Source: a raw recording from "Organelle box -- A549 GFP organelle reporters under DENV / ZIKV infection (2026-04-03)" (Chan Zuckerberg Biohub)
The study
Live A549 human lung adenocarcinoma cells, each well carrying one GFP-tagged organelle marker, were filmed uninfected or after adding dengue or Zika virus, on a spinning-disk confocal. The collection allows organelle markers and cell shape to be compared across conditions over time.

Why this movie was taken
It is one of nine fields from the Zika virus well (D4) with this marker; 17 uninfected and 8 dengue fields were also filmed. It was not chosen for what it shows. Two grey panels show the same field. Left: GFP-tagged RPL36, a ribosome marker, as a maximum projection that may not span the whole cell depth (gamma 0.7, fixed contrast; the brightest parts can saturate). Right: label-free phase, one plane, reconstructed from brightfield. Scale 0.352 µm per pixel. Only 4 frames, at 0, 6, 12 and 18 h after the first; filming began a few hours after virus was added, dose not given. No channel reports which cells are infected. Cells can move, divide or detach unseen between frames. Bleaching, drift and focus are uncorrected.

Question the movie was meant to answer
In a well given Zika virus, do the RPL36-GFP signal, cell shape or cell number change over 18 h, and if so how?

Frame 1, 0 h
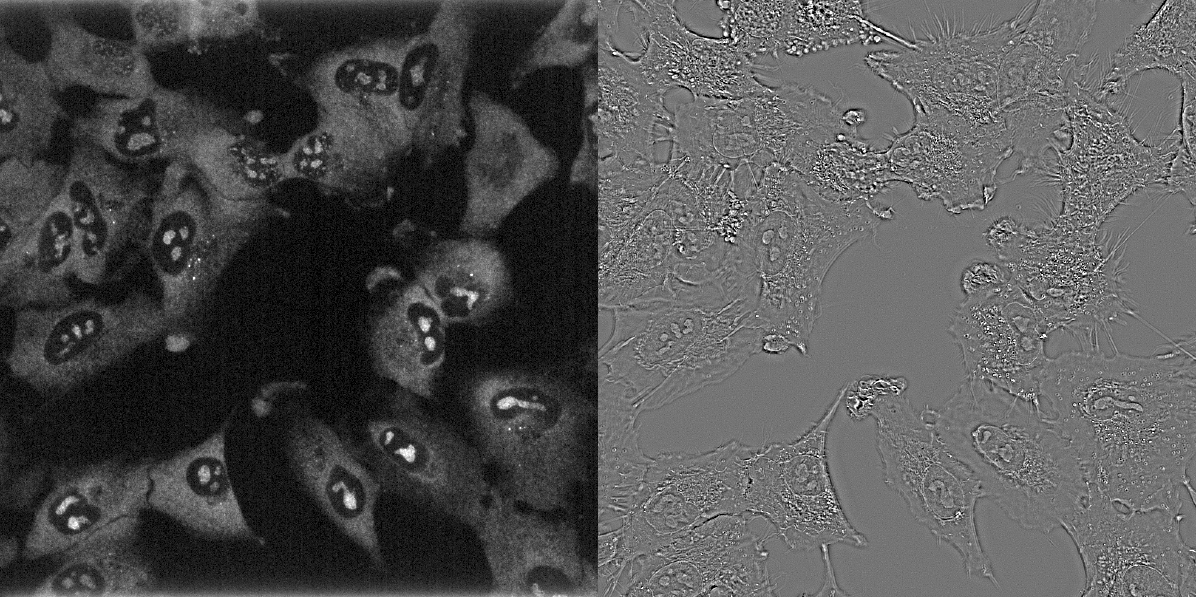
These A549 cells are building and using ribosomes, and some are dividing; RPL36-GFP shows both. RPL36, a large-subunit protein, is made in the cytoplasm, imported into the nucleus, assembled with rRNA into pre-60S particles in the nucleolus, then exported for translation. The frame fits this: nucleoli are brightest, the surrounding nucleoplasm is dark, consistent with little free protein there, and the cytoplasm holds a diffuse pool, presumably mostly mature subunits.

Zika virus depends on this machinery. In other work it replicates on remodelled perinuclear ER (PMC6971992), and in neurons its capsid protein enters and disrupts nucleoli (PMC5709411). The movie asks whether ribosome distribution, cell shape or cell number then changes.

Most cells are spread around a cell-free gap. One angular cell near the right edge has no nucleoli and only a faint dark patch where the nucleus should be: it is probably in mitosis, with the envelope open and ribosomes mixing around condensed chromosomes. Two neighbouring nuclei above the gap hold many small foci, and an upper-left pair holds fainter ones, as expected of daughters rebuilding nucleoli after mitosis; nucleolar stress is a less likely reading. Two touching cells beside the gap have indented nuclei, small granular bodies nearby are probably debris or dying cells, and scattered cytoplasmic puncta could be lysosomes or tag aggregates. None of this identifies an infected cell.

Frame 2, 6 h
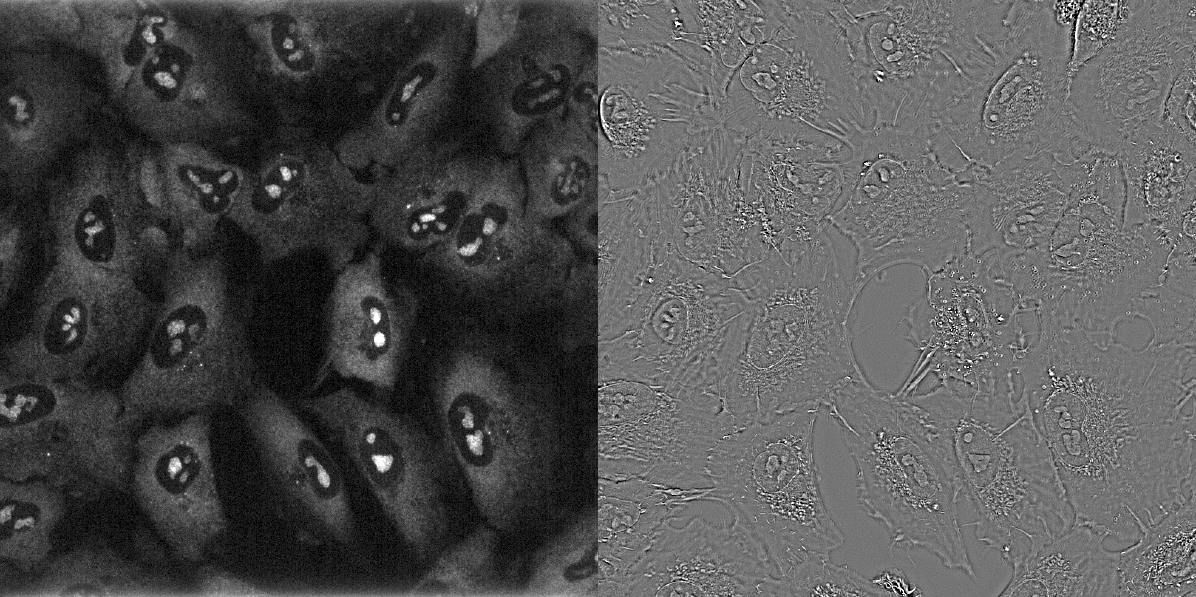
The A549 cells have spread into most of the open space, leaving a small oval gap and a narrow channel between the lower cells; bare substrate falls from roughly a sixth of the field to about 3%. Visible nuclei are about as numerous as before (about 24, against 25), so spreading and migration did more than division, although cells may have divided or crossed the field edge unseen.

Typical RPL36-GFP brightness in the cytoplasm falls by about a quarter while nucleoli stay bright, yet the signal summed over the whole field is unchanged within 3%. The ribosomes therefore seem to be spread over more area as cells flatten, rather than lost; bleaching would have dimmed nucleoli too. The compact cell still bordering the gap stays brighter, and granules elsewhere gather around nuclei above broad, clear margins.

The mitotic-looking cell is no longer there, and no nucleus clearly keeps the many-foci pattern; nuclei above the gap hold a few larger nucleoli. If they are the same cells, daughters have merged their foci into mature nucleoli, though none could be followed. Nothing here shows widespread Zika-induced death or nucleolar breakdown.

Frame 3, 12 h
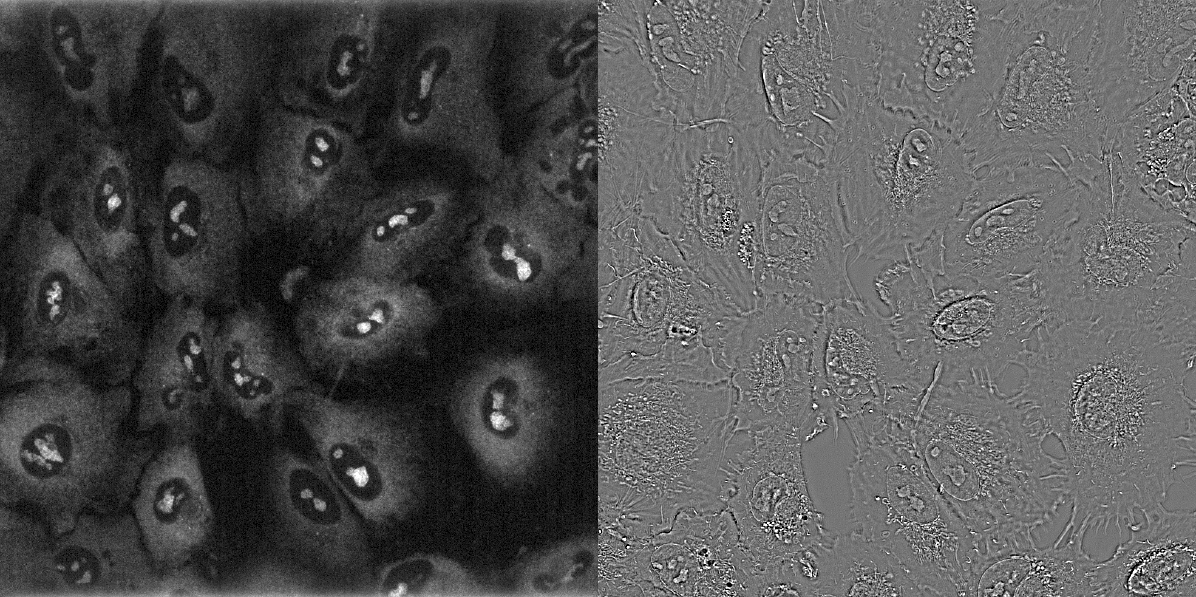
The cells keep closing the monolayer. The formerly compact cell beside the gap has spread, turned its nucleus and pushed out a broad ruffled margin, reducing the gap to a small wedge; bare substrate is now about 1% of the field. Its RPL36-GFP cytoplasm dims by about a quarter as it flattens while its nucleoli remain bright, supporting thinning over a loss of ribosomes; the whole-field signal is still unchanged.

Nucleoli are stable in some cells: one lower cell keeps its large nucleolus and small round companion, so it probably did not pass through mitosis. Its neighbour now has two dimmer nucleolar bodies instead of a bright bar, perhaps from remodelling, reduced ribosome assembly or a different focal height. Two adjacent cells left of the gap, where one prominent nucleus lay before, may be daughters, though division was not captured. One carries a micronucleus with its own bright nucleolar material, which would fit an imperfect chromosome segregation.

A cell at the right edge has a nucleus with normal nucleoli and, around it, about six rounded compartments, up to 4 to 5 µm across, that exclude ribosomes. They lack nucleolar signal, and phase shows matching round outlines, so they are probably cytoplasmic vacuoles. Zika causes ER-derived vacuolation in other work (PMC6971992), making this the best candidate for a virus effect here, but one unmarked cell cannot establish it. Cell number appears similar, without widespread death.

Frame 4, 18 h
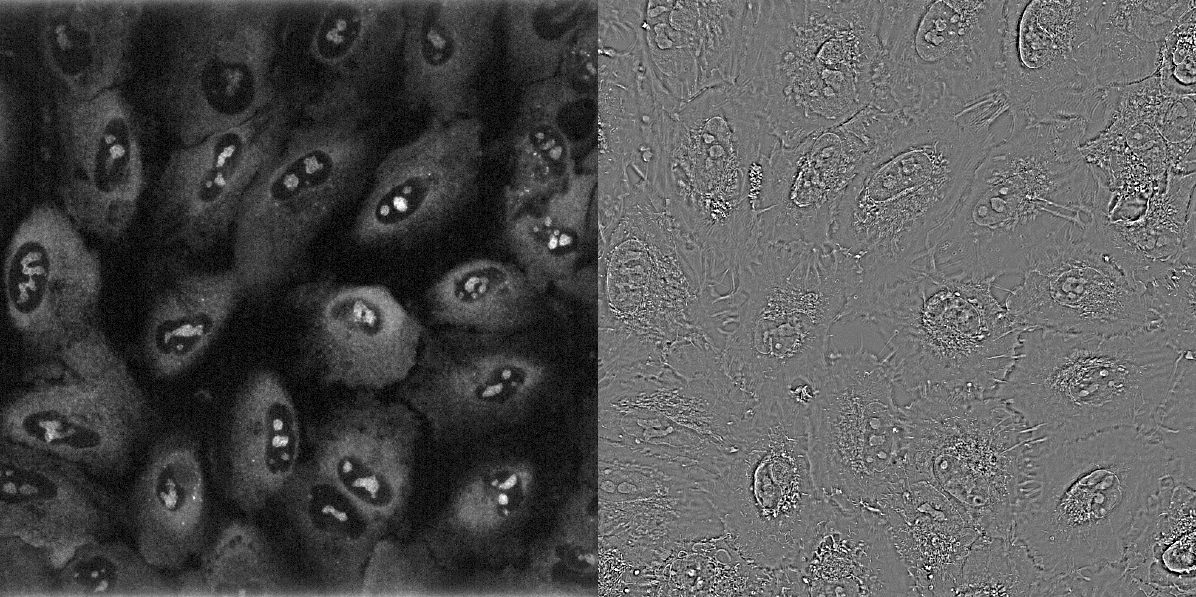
The A549 cells have nearly completed the monolayer, and they keep shifting within it. The old wedge is covered, and only a small smooth patch beside the central cell may still be open. If the two cells left of the gap are the same ones, their nuclei have separated from about 21 to 48 µm, but no micronucleus is visible now, so their identity is uncertain. The central cell's RPL36-GFP cytoplasm has brightened again up to a sharp edge, probably because it is thicker where neighbours confine it, so its earlier dimming was not lasting ribosome loss.

Nucleoli keep remodelling. In the lower pair, one cell retains its large body and small companion, while its neighbour's two bodies now form a linked bar, which weakens the idea of failing ribosome assembly. The central cell's nucleolus has become a lumpy mass with dark holes.

Near the right edge, a cell now has bright cytoplasmic puncta, and beside it lie a round ribosome-free compartment and, in phase, a large bright-rimmed one. These suggest that vacuolation and local stress persist there, although the earlier vacuolated cell cannot be matched with certainty. At lower right, ribosomes pool beside an indented nucleus; Zika can remodel perinuclear ER, but cell shape or overlap could explain it.

About 27 nuclei are visible and no cell is clearly in mitosis, so cells have neither been lost in number nor visibly multiplied much. Any Zika effect in this field is confined to a few cells and remains unproven.

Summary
A549 cells assemble RPL36 into large ribosomal subunits in the nucleolus and export them to the cytoplasm, where ribosomes translate. RPL36-GFP marks both pools throughout, as bright nucleoli inside dark nucleoplasm, surrounded by a diffuse cytoplasm. At 0 h the cells were spread around a large cell-free gap; one was probably in mitosis and two pairs of nuclei held many small foci, as in recent daughters. By 6 h the cells had spread into most of the gap, cutting bare substrate from roughly a sixth of the field to about 3%, and typical cytoplasmic signal fell by about a quarter while nucleoli stayed bright. The field's total signal did not change, so thinning of flattened cells fits better than ribosome loss. At 12 h the compact cell beside the gap had flattened and dimmed too, and at 18 h what appears to be the same cell was brighter again. A cell at the right edge had probable vacuoles at 12 h. By 18 h the monolayer was nearly closed. Following individual cells across six hours is an inference, so proposed divisions and nucleolar remodelling are less certain than closure of the gap.

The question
Partly. Cell shape changed: cells spread, flattened and closed the gap, mostly between 0 and 6 h. Three uninfected fields close their gaps in the same way, so this is not a Zika effect. RPL36-GFP thinned in the cytoplasm but stayed strong in nucleoli, and its field total stayed within 3%; in the uninfected fields the total rose by about a third to a half as cells multiplied. Visible nuclei here were about 25, 24, 23 and 27, whereas hand counts roughly doubled in the uninfected fields and rose about 1.7-fold in two other Zika fields. No widespread death is seen. Slower growth under Zika is therefore possible, but this field started denser, cells cross its edges, and fields from one well are not independent. Two other Zika fields contain several vacuolated cells at 12 to 18 h, and one has rounded, probably dying cells; the uninfected fields show no comparable clusters. That supports a virus effect in the well, but with infected cells unmarked it does not prove one in this field.

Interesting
1. A probable mitotic cell and two pairs of many-foci nuclei are present at 0 h, but no clear example follows. The three uninfected fields contain mitotic cells at 12 h and mitotic or many-foci cells at 18 h. The pattern is therefore ordinary division, and its absence later might mean slowed division; Zika reduces proliferation of neural progenitors (PMC5180086). Confidence is moderate for the first reading, low for the second. Imaging every 10 minutes with a chromatin marker, in all wells, would tell.

2. The right-edge cell at 12 h has rounded, ribosome-free compartments outside its nucleus, like those in the two other Zika fields. ER-derived vacuolation is known for Zika (PMC6971992). A link is plausible but unproven, since one uninfected cell also has a few small dark bodies beside its nucleus. Staining for Zika envelope protein or double-stranded RNA with an ER marker, in infected and uninfected wells, would test it.

3. Cytoplasmic RPL36-GFP follows cell spreading, while nucleoli stay bright and the field total stays flat. Total ribosome content may be stable as thickness changes. Confidence is moderate, since the projection may miss part of the cell and cells cross the edges. Full-depth stacks with a volume dye would separate concentration from thickness.

